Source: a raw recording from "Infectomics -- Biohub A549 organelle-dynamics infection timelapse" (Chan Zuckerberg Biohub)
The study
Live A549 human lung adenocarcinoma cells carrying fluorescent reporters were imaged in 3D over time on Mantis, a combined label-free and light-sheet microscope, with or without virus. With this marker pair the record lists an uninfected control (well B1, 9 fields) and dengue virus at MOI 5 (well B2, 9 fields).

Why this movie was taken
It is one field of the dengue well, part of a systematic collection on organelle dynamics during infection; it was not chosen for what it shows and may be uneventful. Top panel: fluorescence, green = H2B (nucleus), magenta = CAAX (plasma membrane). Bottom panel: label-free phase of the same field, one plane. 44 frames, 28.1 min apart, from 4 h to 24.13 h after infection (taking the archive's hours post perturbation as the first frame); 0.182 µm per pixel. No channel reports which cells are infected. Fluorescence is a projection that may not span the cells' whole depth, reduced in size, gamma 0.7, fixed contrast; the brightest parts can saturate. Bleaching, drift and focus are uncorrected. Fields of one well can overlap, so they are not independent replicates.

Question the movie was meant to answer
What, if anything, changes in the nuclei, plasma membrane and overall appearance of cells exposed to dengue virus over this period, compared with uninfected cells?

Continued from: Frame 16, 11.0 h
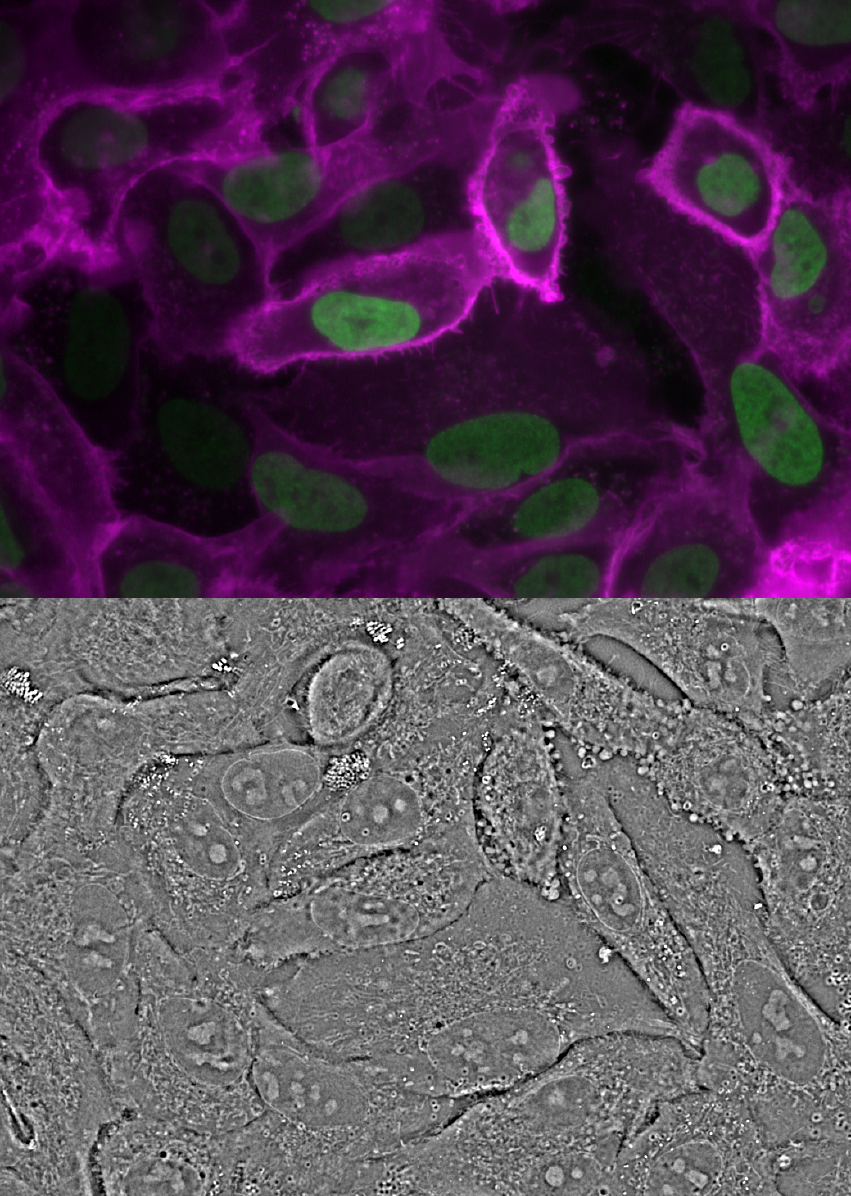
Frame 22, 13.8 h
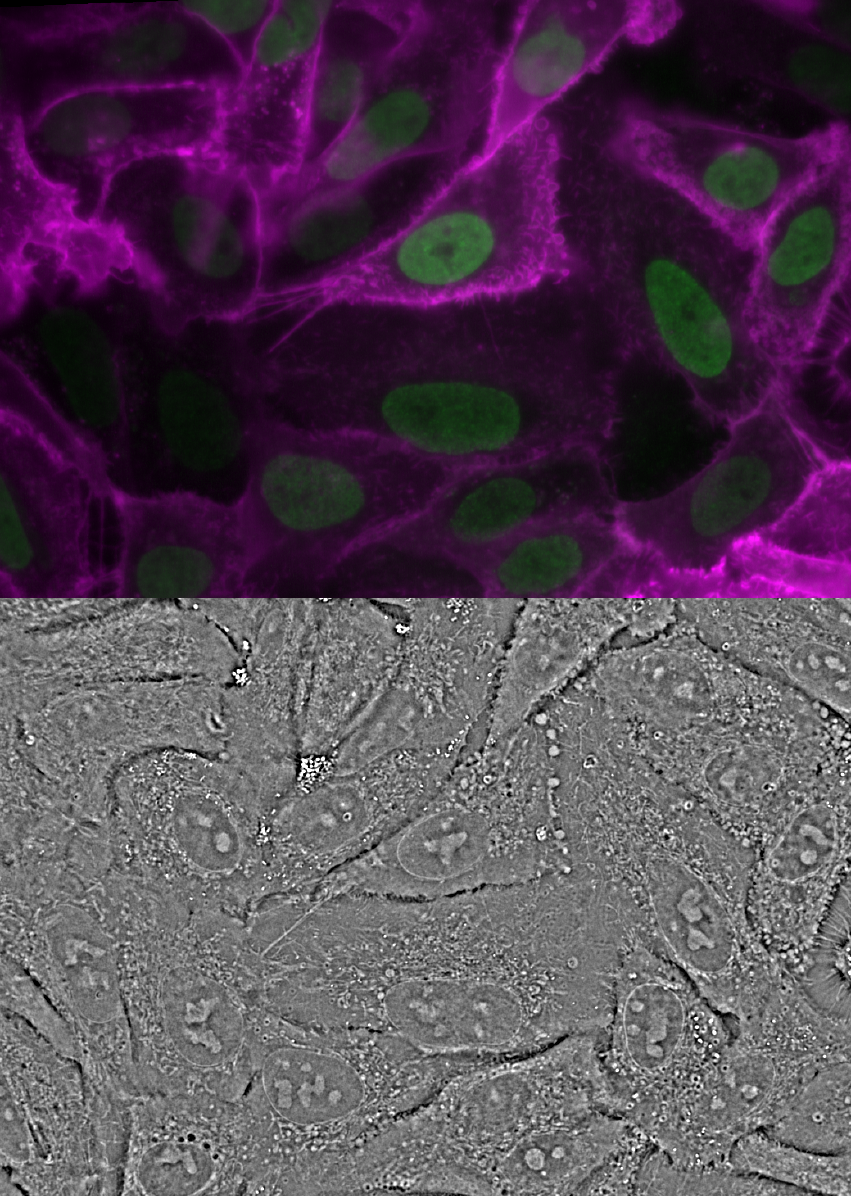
The lobed-nucleus cell recovers from its contraction. It respreads upward by 12.0 h, then crawls away as a spindle, with a whole oval nucleus and fewer blebs, which argues against the death considered earlier. Its small nuclear lobe is no longer distinct; whether it merged or lies outside the imaged depth is unclear.

As that neighbour leaves, the bright square cell builds a broad ruffled front where it had been and becomes triangular, trailing retraction fibres from its narrowing rear. CAAX rings near the front at 12.0–12.4 h may be blebs or macropinosomes.

The weakly labelled spindle cell slides downward and shortens as the neighbour to its right moves up past it. The growing CAAX-dark patch holds its nucleus and nucleoli in phase, so it is a poorly expressing cell, not a hole.

The domed cell at the upper left finally flattens and elongates by 13.8 h, so its respreading was slow rather than stalled. The sheet remains motile and shows no clear dengue injury, though new virions could by now be forming unseen.

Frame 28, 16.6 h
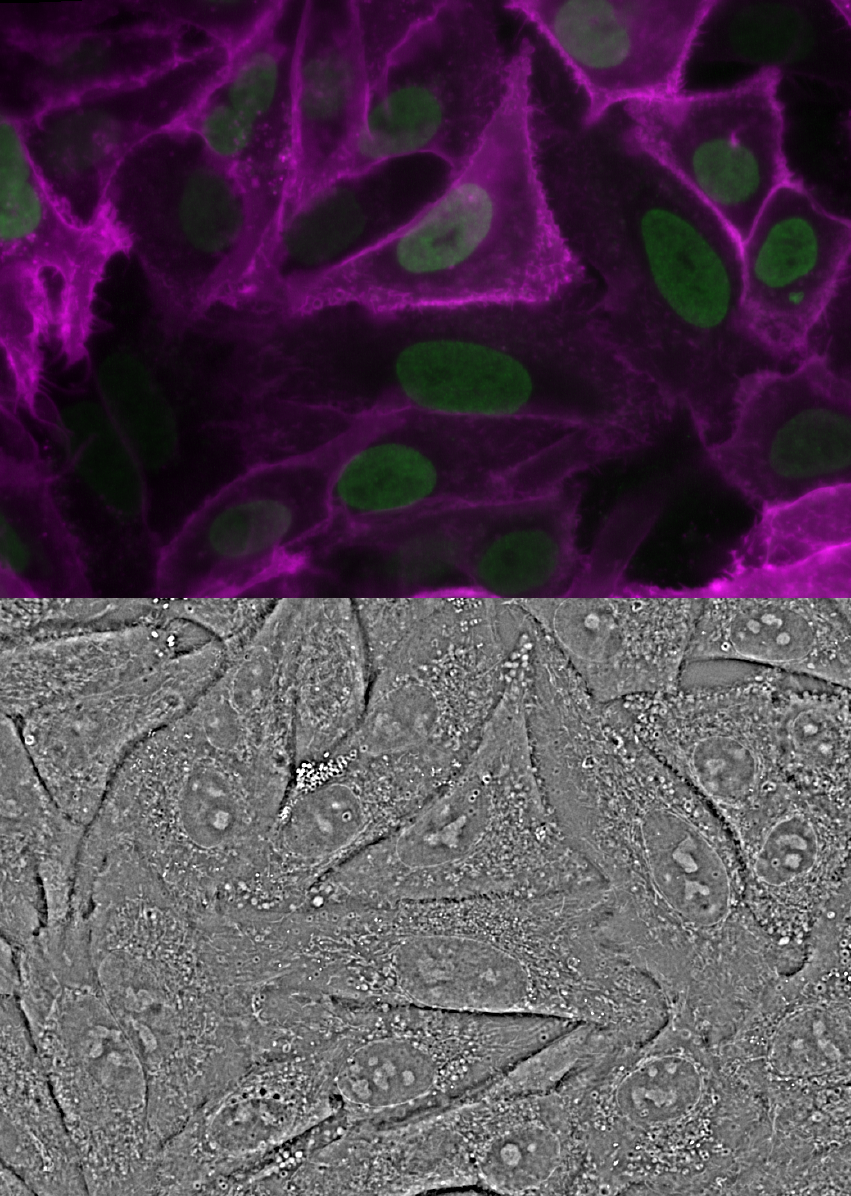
The pair's lower cell is probably losing the integrity of its micronucleus. The small H2B body, about 6–7 µm² and half as bright as the nucleus for most of 6–12 h, has shrunk to 2–3 µm²; between 14.8 and 16.6 h its H2B brightens nearly fourfold while the main nucleus stays steady. Focus would not produce that contrast, so its chromatin has compacted. Micronuclei often rupture irreversibly in other work (PMC8080619), and collapse after rupture is a plausible guess, but no marker here reports the envelope.

The sheet meanwhile trades neighbours. The lobed-nucleus cell leaves the triangular cell by 14.3 h, then spreads and meets the pair's upper cell by about 15.2 h. The triangular cell quickly fills the vacated space with a tapered tip, then holds its ruffled shape, probably through balanced protrusion and contraction.

The weakly labelled cell at the lower right is uncovered further, mainly between 14.3 and 15.2 h, as its right neighbour shifts aside and the strongly labelled cell below pulls back, leaving thin fibres. Its nucleus and nucleoli remain intact in phase, so this is not cell loss.

Near the upper left, a nucleus moves inward and now looks double, and the late-flattening daughter thickens again. No death or dengue-specific injury is visible.

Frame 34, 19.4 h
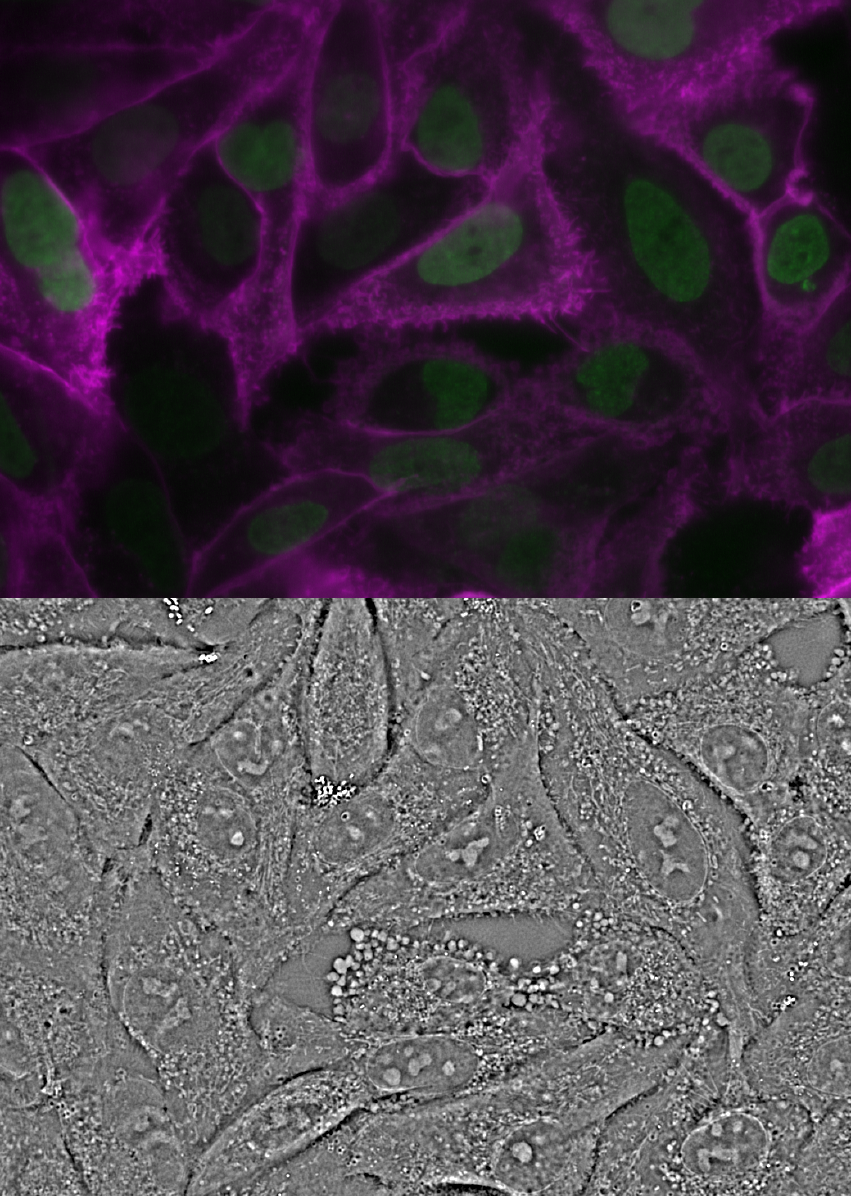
The large central cell divides, the first mitosis here in which the chromosomes can be followed throughout. Its nucleus is still flat and in interphase at 17.6 h. By 18.0 h the cell has rounded up around a clump of condensed chromosomes, leaving retraction fibres across the space it held. By 18.5 h two round daughters hold separate chromatin masses, and by 19.4 h they are flattening around decondensing, irregular nuclei. Reaching separation within an hour argues against a prolonged mitotic arrest. Round bodies crowd the daughters' margins from 19.0 h, probably blebs as the cortex relaxes and the cells respread; this supports the post-division reading of the blebbed pair at 4 h.

A neighbour above advances a ruffled lamella into the vacated space, but some substrate stays bare. The double-looking nucleus near the upper left draws into one notched nucleus, favouring lobing over binucleation. The pair's lower cell keeps its compacted H2B body, more than twice as bright as its nucleus at 17–18 h; it then moves up to the nuclear edge and by 19.4 h touches it and looks looser. Cells in this well can still divide, though this cell's infection status is unknown.

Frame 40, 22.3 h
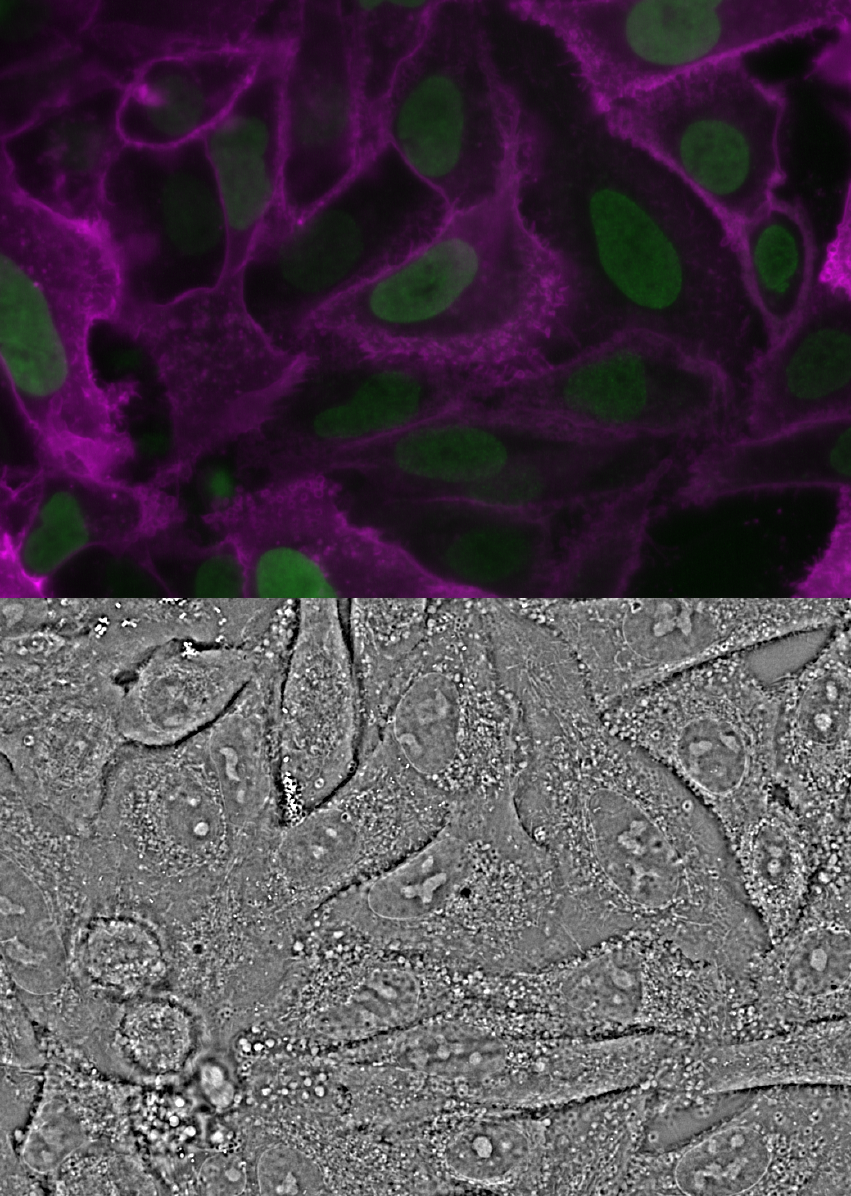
Division and probable death now occur side by side. Near the upper left a cell rounds up by 20.4 h and is two cells by 20.9 h; both are respreading by 22.3 h. The weakly labelled lower-left cell stays flat through 21.3 h, then contracts into a kite shape with a mottled nucleus at 21.8 h, probably condensing chromatin. By 22.3 h two equal round cells, each with faint H2B, take its place, so it very likely divided.

Just below, a cluster of bubbling bodies erupts at 21.8 h, and by 22.3 h a refractile body there holds a small, compact H2B mass. The spindle-shaped cell beside it, whose oval nucleus was present at 21.3 h, has vanished, so it is probably the parent. Apoptosis is plausible. Dengue can kill cells, but so can failed mitosis or light stress.

The central daughters close most of the gap by about 20.9 h and regain nucleoli, though small round bodies still line their margins. The nucleus near the upper left keeps its notch but stays one body, favouring lobing.

The pair's lower cell begins to fail: its nucleus shrinks from about 116 µm² at 19.4 h to 78 µm² at 22.3 h and dims, while its sister's holds. Its small H2B body opens into a ring and stays attached to the nuclear edge.

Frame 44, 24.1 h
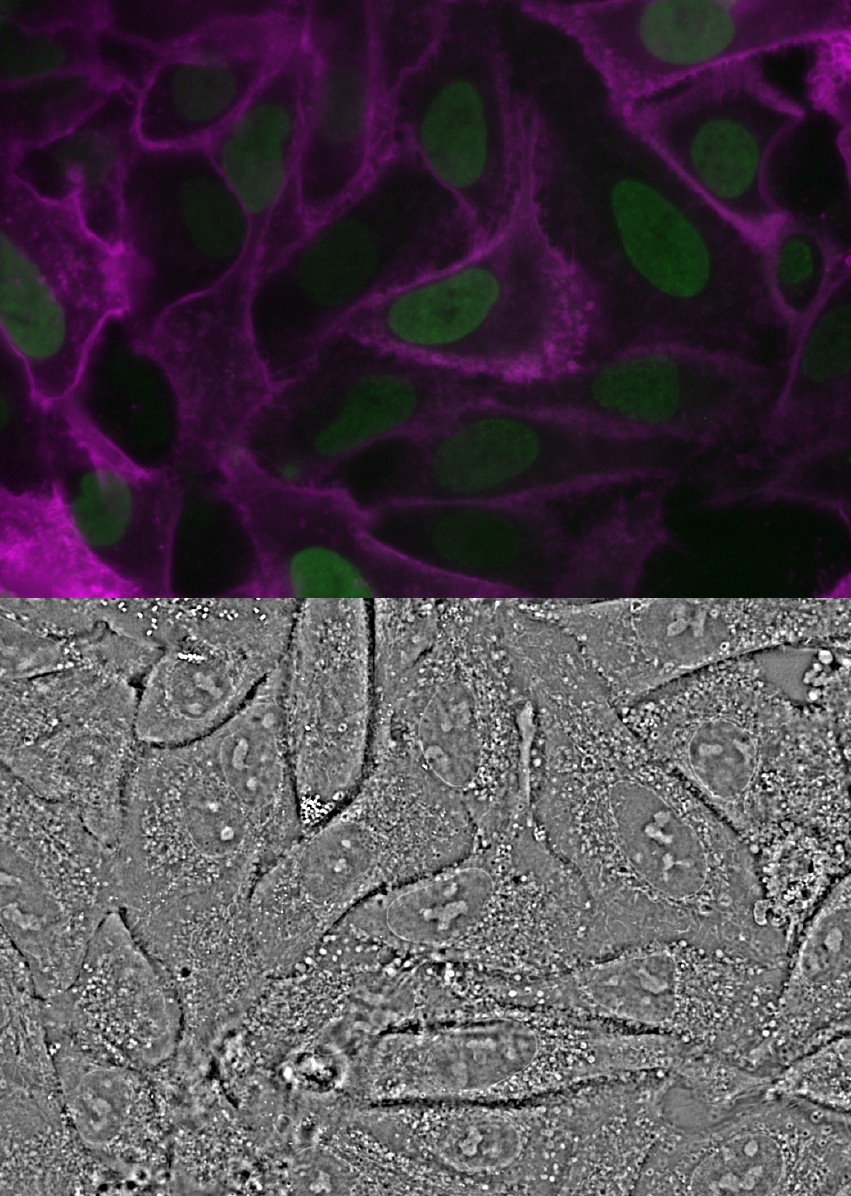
The lower-left division completes: the two round daughters flatten by 22.7–23.2 h and slide apart by 24.1 h. Each is a separate, poorly labelled cell, and by 23.7 h both have outlined nuclei with nucleolus-like densities inside, confirming productive division. The upper-left daughters also keep respreading.

The dying cell's remains are being displaced. Its compact H2B mass fades from 22.7 h, neighbours' membrane extends across the spot, and a refractile body with a faint H2B remnant sits further inward by 24.1 h. Neighbours are probably sealing the sheet beneath the debris; engulfment is not shown.

The pair's lower cell, which carried the probable micronucleus, is now clearly failing. Its nucleus shrinks from about 78 µm² at 22.3 h to 44 µm² at 24.1 h and keeps dimming, the attached H2B body is last distinct at 22.7 h, and in phase the cell is granular, round and bubbly by 24.1 h. Hours of shrinkage without condensed chromosomes argue against mitotic rounding; early death is more likely, though chromatin leaving the imaged depth may add to the loss.

Most cells otherwise keep intact nuclei and membranes at about 24 h. Scattered damage beside continued division reveals no dengue signature within this field.

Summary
A549 cells form a motile sheet in which actin-driven protrusion, contraction and contact remodelling continually redistribute cells, while deformable nuclei follow these forces. From 4.5 to 7.7 h neighbours exchanged territory and lobed nuclei stretched, rounded or turned. One lobed-nucleus cell advanced with a blebbing front at 9.1 h, contracted by 10.1 h and respread by 12.0 h, showing that contraction and blebbing were reversible.

Cells also kept dividing. The clearest mitosis was the large central cell's: rounded with condensed chromosomes at 18.0 h, two daughters at 18.5 h, respreading by 19.4 h. Other divisions occurred near the upper left at 7.3–7.7 h and 20.4–20.9 h, and at the lower left at 21.8–22.3 h.

One spindle-shaped cell probably died at 21.8–22.3 h. A second, carrying a probable micronucleus since at least 5.9 h, lost nuclear size from about 19.9 h and was round and bubbly at 24.1 h. Most other cells kept intact nuclei, nucleoli and borders.

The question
This movie answers the question only partly. Within this field, exposure to dengue was followed by no uniform nuclear collapse, widespread membrane loss or sheet destruction up to 24.1 h, and at least some cells still cycled.

Three uninfected fields show that two gradual changes are not specific to dengue. Small bright phase granules rose about 40% here, 41–46% in two other dengue fields and 31–53% without virus. Mean CAAX signal fell to about a quarter here and to 28–29% in the controls, so bleaching is the likely cause. Division, surface blebs and late cell elongation also occur without virus.

Late death is the remaining candidate. Refractile, fragmented cells accumulate in the two other dengue fields, from about 13–17 h onward, whereas no clear fragmented cluster was seen in the three uninfected fields. This is suggestive only: there is one well per condition, fields of one well may overlap, local density differs and infection is unmarked.

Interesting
1. *A micronucleus that compacts before its cell fails.* The right-hand pair's lower cell held a round H2B body about 3 µm across. It shrank, then brightened nearly fourfold from 14.8 to 16.6 h while the nucleus did not, and met the nucleus at 19.4 h. The same cell's nucleus then fell from about 116 to 44 µm² by 24.1 h. Confidence is high for the sequence, moderate for micronuclear rupture (common in other work, PMC8080619) and low for rupture causing the decline. Test with a nuclear-import reporter, lamin B1 and cGAS, a caspase reporter and viral staining.

2. *Possible excess death in the dengue well.* Confidence is moderate for the difference between the fields compared, low for a viral cause. Count deaths blind in all nine fields of replicate wells, with a caspase reporter and viral NS3 or E staining to ask whether dying cells are infected or bystanders.

3. *Nuclear lobes are reversible.* The triangular cell's lobed nucleus became a smooth oval by 11.0 h as the cell elongated, suggesting a compliant lamina under cytoskeletal tension. Confidence is high for reshaping, moderate for the mechanism. Test with myosin inhibition, lamin A/C measurement and LINC-complex disruption.

